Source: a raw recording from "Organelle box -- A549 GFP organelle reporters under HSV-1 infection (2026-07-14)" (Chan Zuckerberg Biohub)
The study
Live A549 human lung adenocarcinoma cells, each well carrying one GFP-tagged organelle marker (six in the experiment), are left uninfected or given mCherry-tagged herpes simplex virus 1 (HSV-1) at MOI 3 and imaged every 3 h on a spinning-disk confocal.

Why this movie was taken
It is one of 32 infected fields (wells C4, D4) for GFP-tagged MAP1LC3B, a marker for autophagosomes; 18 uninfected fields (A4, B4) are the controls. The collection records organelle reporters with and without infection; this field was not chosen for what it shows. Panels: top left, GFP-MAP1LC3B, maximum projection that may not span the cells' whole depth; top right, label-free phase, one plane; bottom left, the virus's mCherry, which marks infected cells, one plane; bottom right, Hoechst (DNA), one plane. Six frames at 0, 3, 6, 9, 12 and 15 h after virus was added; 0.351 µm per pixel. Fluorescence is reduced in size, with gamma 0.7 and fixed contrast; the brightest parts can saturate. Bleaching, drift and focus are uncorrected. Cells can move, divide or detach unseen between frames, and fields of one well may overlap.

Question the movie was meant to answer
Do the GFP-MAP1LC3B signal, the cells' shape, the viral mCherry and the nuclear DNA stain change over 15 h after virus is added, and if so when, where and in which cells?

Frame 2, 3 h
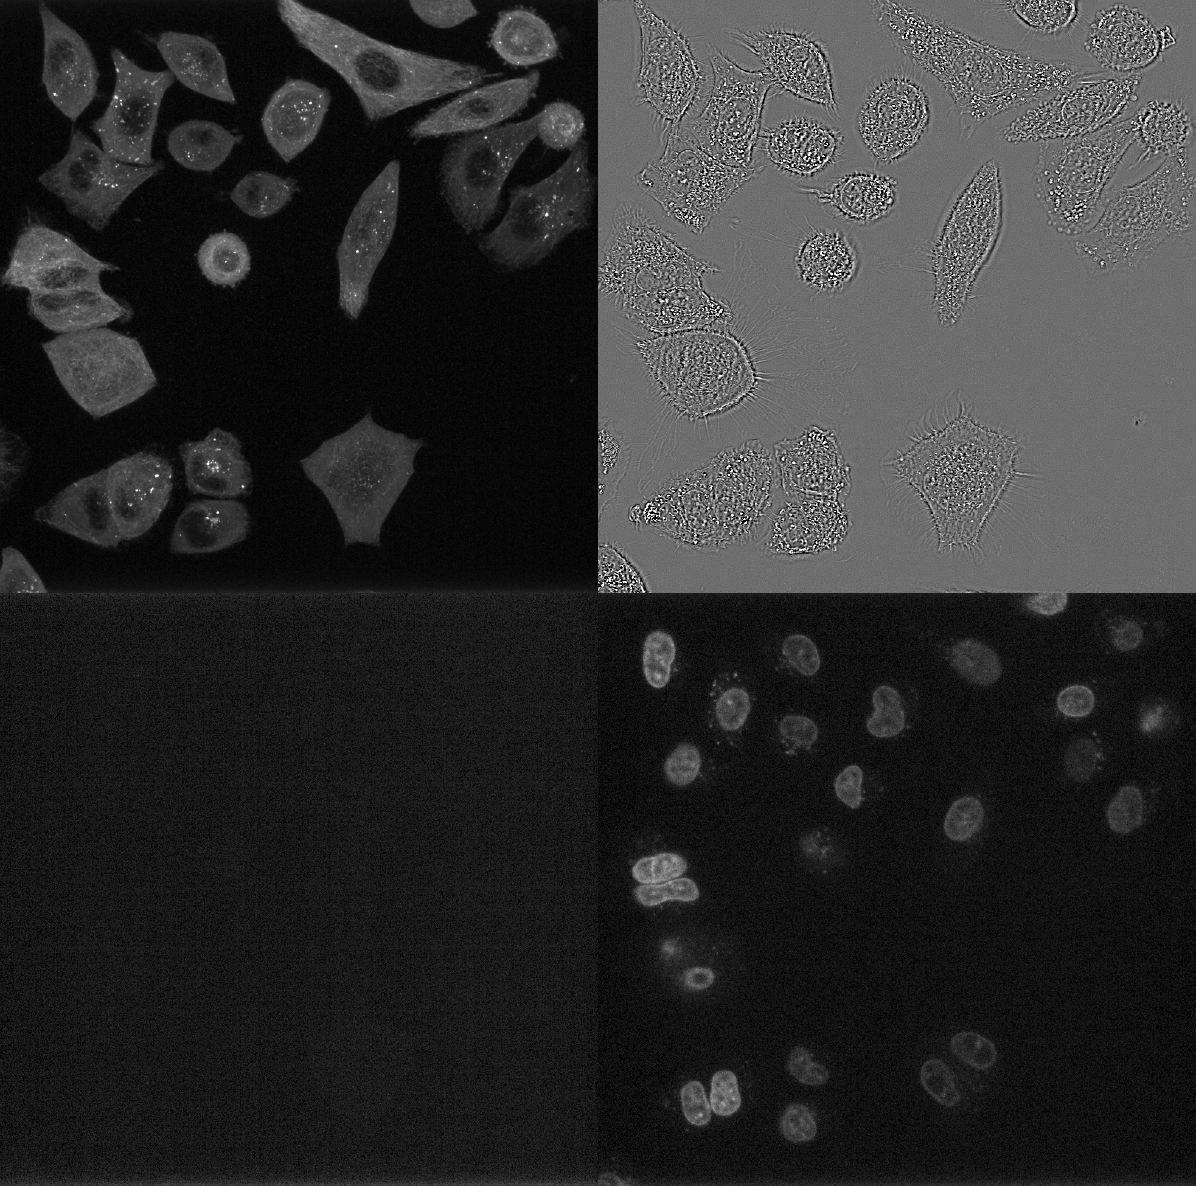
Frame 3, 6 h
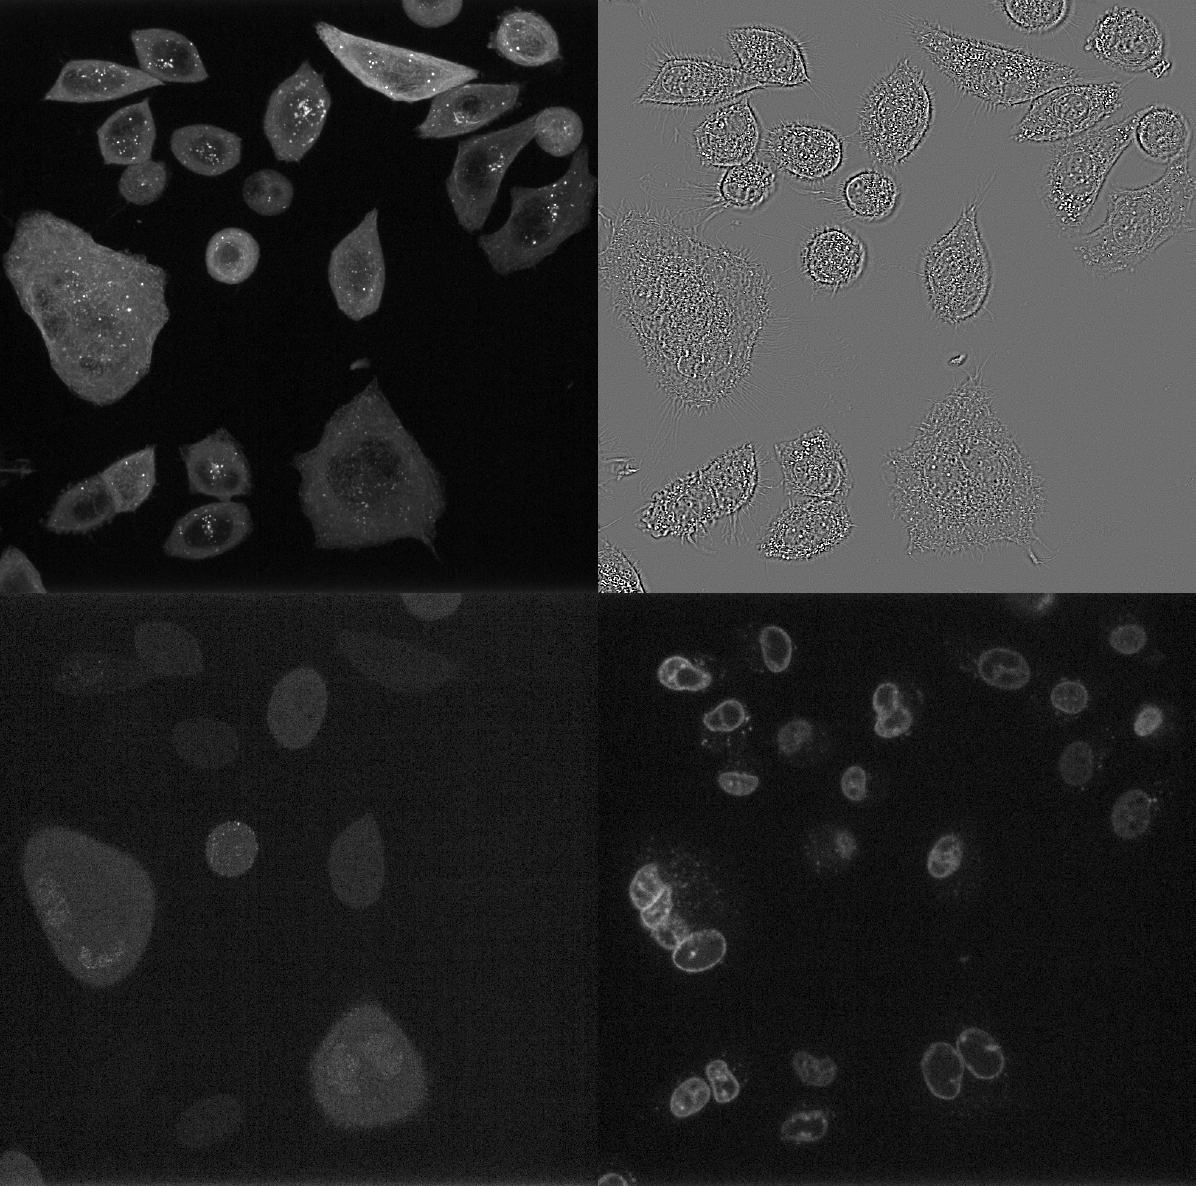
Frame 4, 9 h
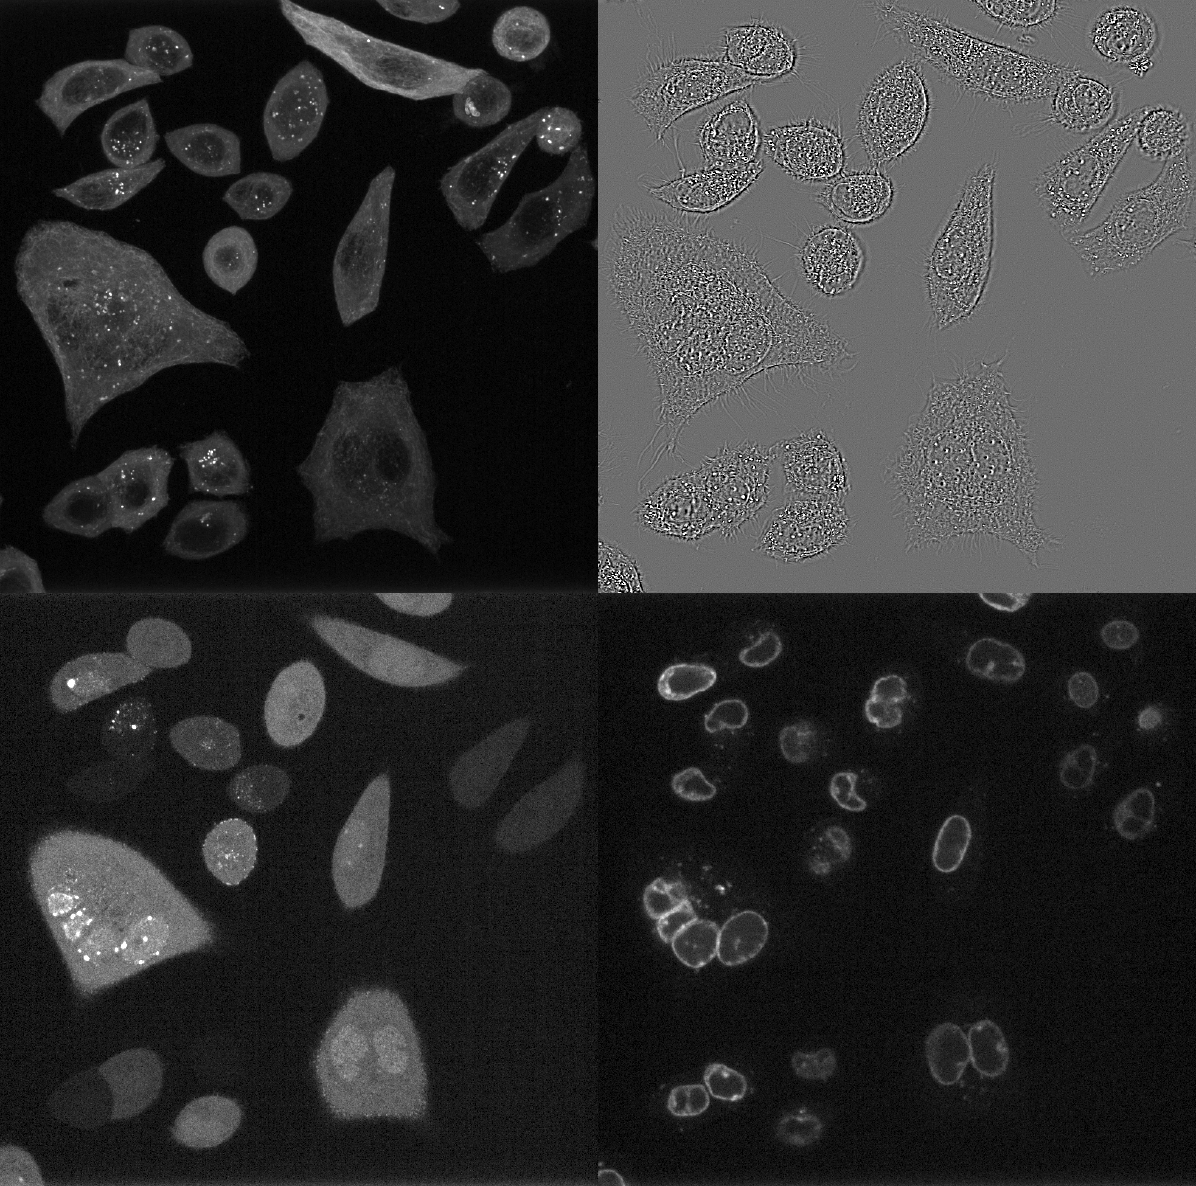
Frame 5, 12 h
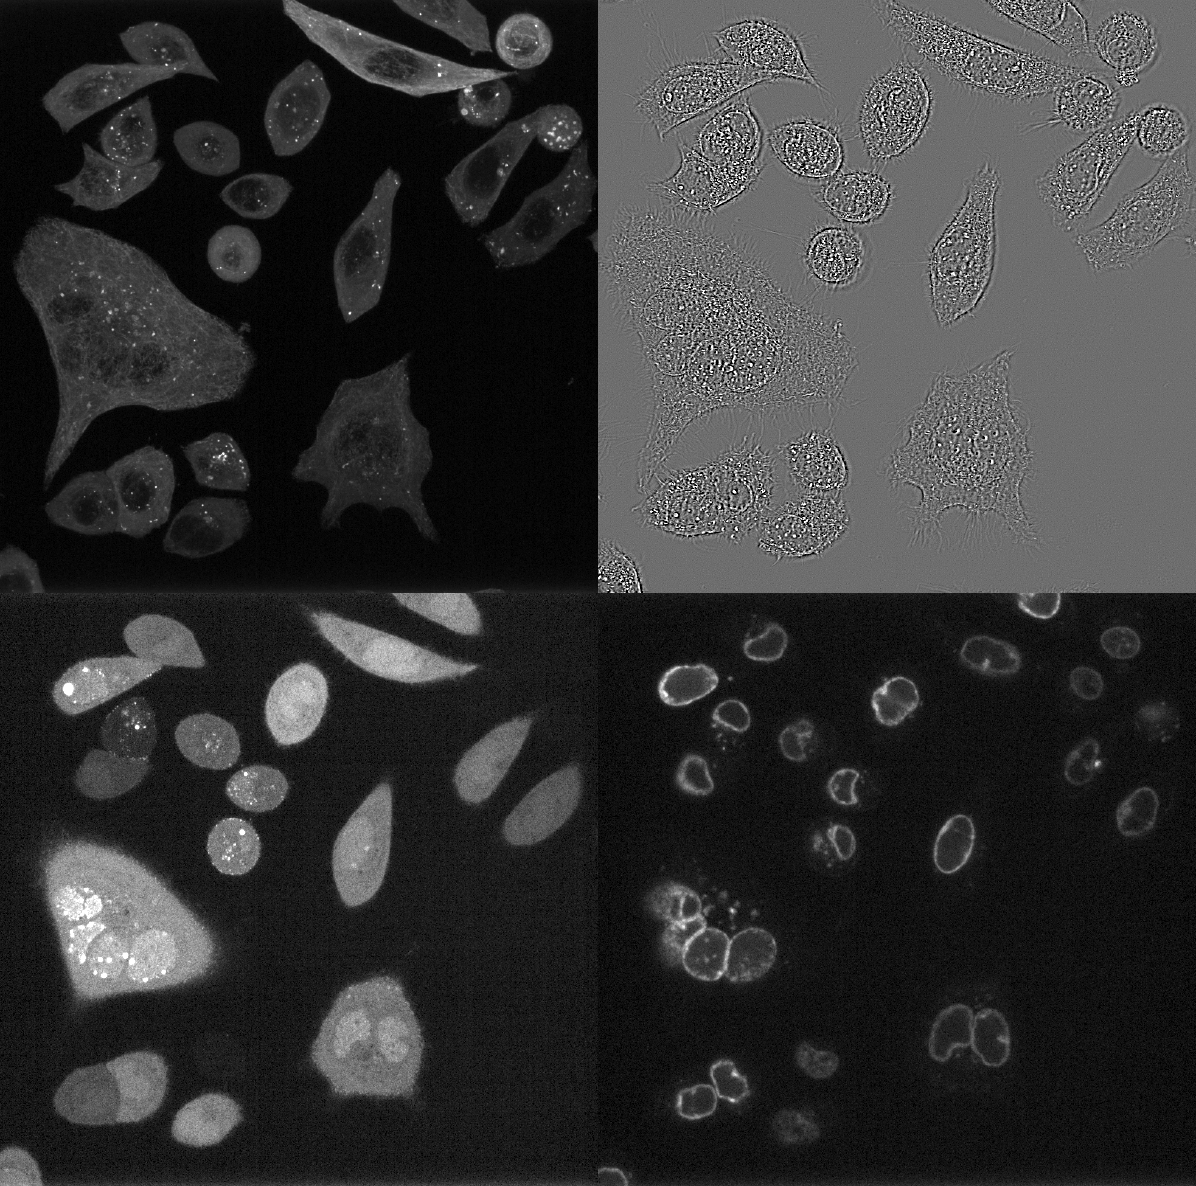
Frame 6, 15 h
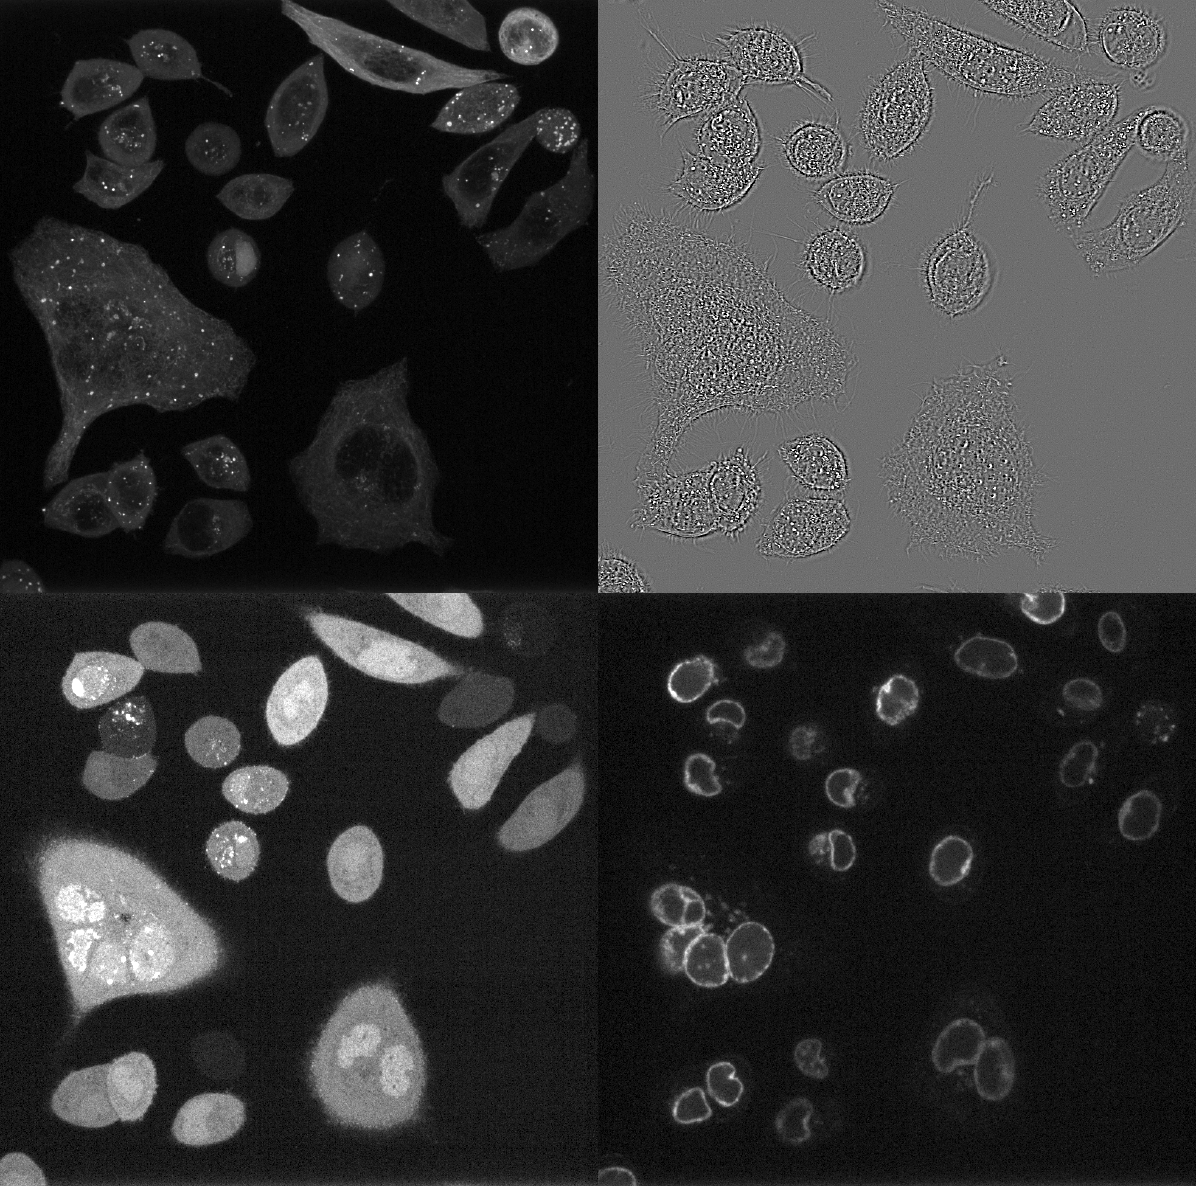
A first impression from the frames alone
Nuclei sharing one cytoplasm organise viral protein differently. Frames: at 9 h the cytoplasmic mCherry is even. The upper-left nuclei hold coarse, net-like or clumped foci, while the lower-right nuclei are fainter inside with discrete foci, several near their edges. By 12-15 h all are filled, but their texture still differs. Hoechst also shows the groups differing: irregular rims on one side, smooth round rims on the other. Knowledge: proteins made in a shared cytoplasm should be available to every nucleus. Inference: progress may be set nucleus by nucleus, by the genomes each received or by its original cell, so fusion mixes the cytoplasm without synchronising the nuclei. This makes the syncytium a natural test of nuclear versus cytoplasmic control.

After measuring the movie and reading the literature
One fused infected cell, two kinds of nuclei
In one cell formed when two herpes-infected lung cells merged between 3 and 6 hours, the nuclei that probably came from one parent held more of the red viral signal, in a coarser pattern at 9 hours, than those from the other, but one fused cell seen in a single focal plane cannot show why.

The tests that would decide this claim, a z-stack of mCherry and Hoechst and a label for viral genomes, are not available, and the striking contrast is seen in 1 of 1 fused cell and in 0 of 3 other infected movies. What follows is narrower than the first reader's inference.

Herpesviruses replicate in nuclei but make proteins in the cytoplasm, so a fused cell asks whether nuclei sharing one cytoplasm behave alike. Here fusion is real: two binucleate cells at 0 and 3 h are one body at 6 h. Which nuclei came from which parent is inferred from position and shape.

At 9 h the cytoplasm is even to about 8%. The upper-left nuclei stand at 1.84 and 1.83 times cytoplasm in hand masks, the lower-right at 1.40 and 1.43. Independent Hoechst masks keep that order at 9, 12 and 15 h but shrink it: 1.47 and 1.90 against 1.30 and 1.39 at 9 h. Moving the masks leaves a narrow separation. Foci are confluent or rim-lining in one group and isolated in the other, and the area above a local-contrast threshold differs (17-26% against 5-6%). Yet overall contrast barely differs, and the isolated spots are the brighter relative to their nuclei. By 12-15 h clipping makes texture in the brighter group unreliable.

Several results oppose a simple story. At 6 h the bright group has no lead. The gap is comparable with ordinary spread between nuclei (IQR 1.02-1.30, n=50). The irregular outlines partly predate fusion, so they need not mark viral stage. Two other fused cells show unequal nuclei (C4_3, D4_13), but their dimmer nuclei tend to be less sharp, and C4_3's order is lost at 18 h. One unfused binucleate cell is matched at 9 and 12 h.

Could the single slice have produced it? In part. Rims of both groups are sharp at 9 h, and a soft and a sharp nucleus in the same group have equal levels at 15 h, so focus is not a full explanation, but it is not excluded. Nuclear dilution is weaker: levels rise slightly with nuclear area across the four infected movies, and Hoechst areas overlap at 15 h while the gap remains.

So the description is confirmed, non-synchrony in this cell is likely, and the cause is untested. No paper accompanies the record. The nearest paper opened, PMC10374626, shows HSV-1 heterogeneity between cells linked to cell state; what remains new is such variation between nuclei in one fused cytoplasm. I found no such comparison in print, from limited searches.

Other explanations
1. Single focal plane (about 25%). For: mCherry and Hoechst are single slices; A Hoechst was blurred at 0 h while B was sharp, so they sat at different heights; A is partly blurred at 12 h; in C4_3 and D4_13 dimmer nuclei tend to have softer rims. Against: at 9 h A and B rims are sharp (0.11-0.12; 0.06-0.10), and B2 at 15 h has a soft rim (0.056) yet the same level as sharp B1. A z-stack would decide; none is available for mCherry or Hoechst.
2. Nuclear size/dilution (about 10%; lowered). My first area gap came from ellipses drawn on mCherry. Hoechst masks give A 884-1663 px and B 1767-2278 px at 9 h, but A 1755-2037 and B 1733-2450 at 15 h, when the level gap remains. Across nuclei level rises weakly with area (rho 0.37, 0.31, 0.44 at 9, 12, 15 h), opposite to dilution. These masks can merge lobes.
3. Ordinary nucleus-to-nucleus variation that happened to fall by group (about 20%): one fused cell cannot exclude it.
4. Uneven cytoplasm or incomplete mixing (about 5%): patches even to 4-8%.
5. Clipping/display: does not make the 9 h median gap, but does remove late texture in A.
6. Tag aggregation: changes what foci mean, not whether nuclei differ. Untested.

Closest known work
NEAREST OPENED: PMC10374626 (passages): single-cell imaging of HSV-1 in HeLa shows highly heterogeneous viral protein between cells, linked to cellular state; there about 80% of infections came from a single virus particle. Same: viral progress varies with the state of the host unit. Differs: separate cells; the search words 'multinucle' and 'syncyt' returned nothing on fused cells. LEFT AS NEW: the same variation appearing between nuclei inside one fused cytoplasm, in one cell.
PMC9431706 (opened, passages): HSV-1 reactivates almost always from a single genome per cell. Differs: no comparison of nuclei within a fused cell in the passages read.
PMC3432071 (opened, passages): tagged VP26 makes nuclear aggregates depending on tag, cell type and progress. Differs: not fused cells; our tag is unknown.
PMC3033373 (opened, passages): VZV polykaryons with capsid protein in nuclear PML cages. Differs: other virus, no comparison by parent cell in the passages read.
PMC8537622 (opened, passages): review of herpesvirus fusion; HSV syncytia often hold no more than 10 nuclei. Differs: nothing on nuclear differences there.
PMC5676043, PMC6570482 (not opened, abstracts): cell-to-cell variation in HSV-1. PMC6546242 (not opened, abstract): replication compartments. PMC10470535 (not opened, abstract): asynchronous Plasmodium nuclei in shared cytoplasm.

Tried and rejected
Corrected: my first draft said A nuclei were two to four times smaller; that used ellipses drawn on mCherry and is withdrawn. Rejected: clipping as cause of the 9 h median gap; uneven cytoplasm. Weakened: size dilution. Not settled: focal plane. Discarded measurements: C4_3 in a check (cytoplasm mask included a bright neighbour; ellipses missed nuclei; redone); D4_13 9 h ratios in a check (two patches off the cell); left nucleus of the unfused binucleate cell at 6 and 15 h in a check (misfit; values 1.16/1.29 and 1.37/1.45, less matched than at 9 and 12 h). A check failed on an indexing error. The automatic masks in a check skip many nuclei and can merge lobes or neighbours. Not possible or not done: z-stacks, genome labelling, other infected fields, blind scoring.

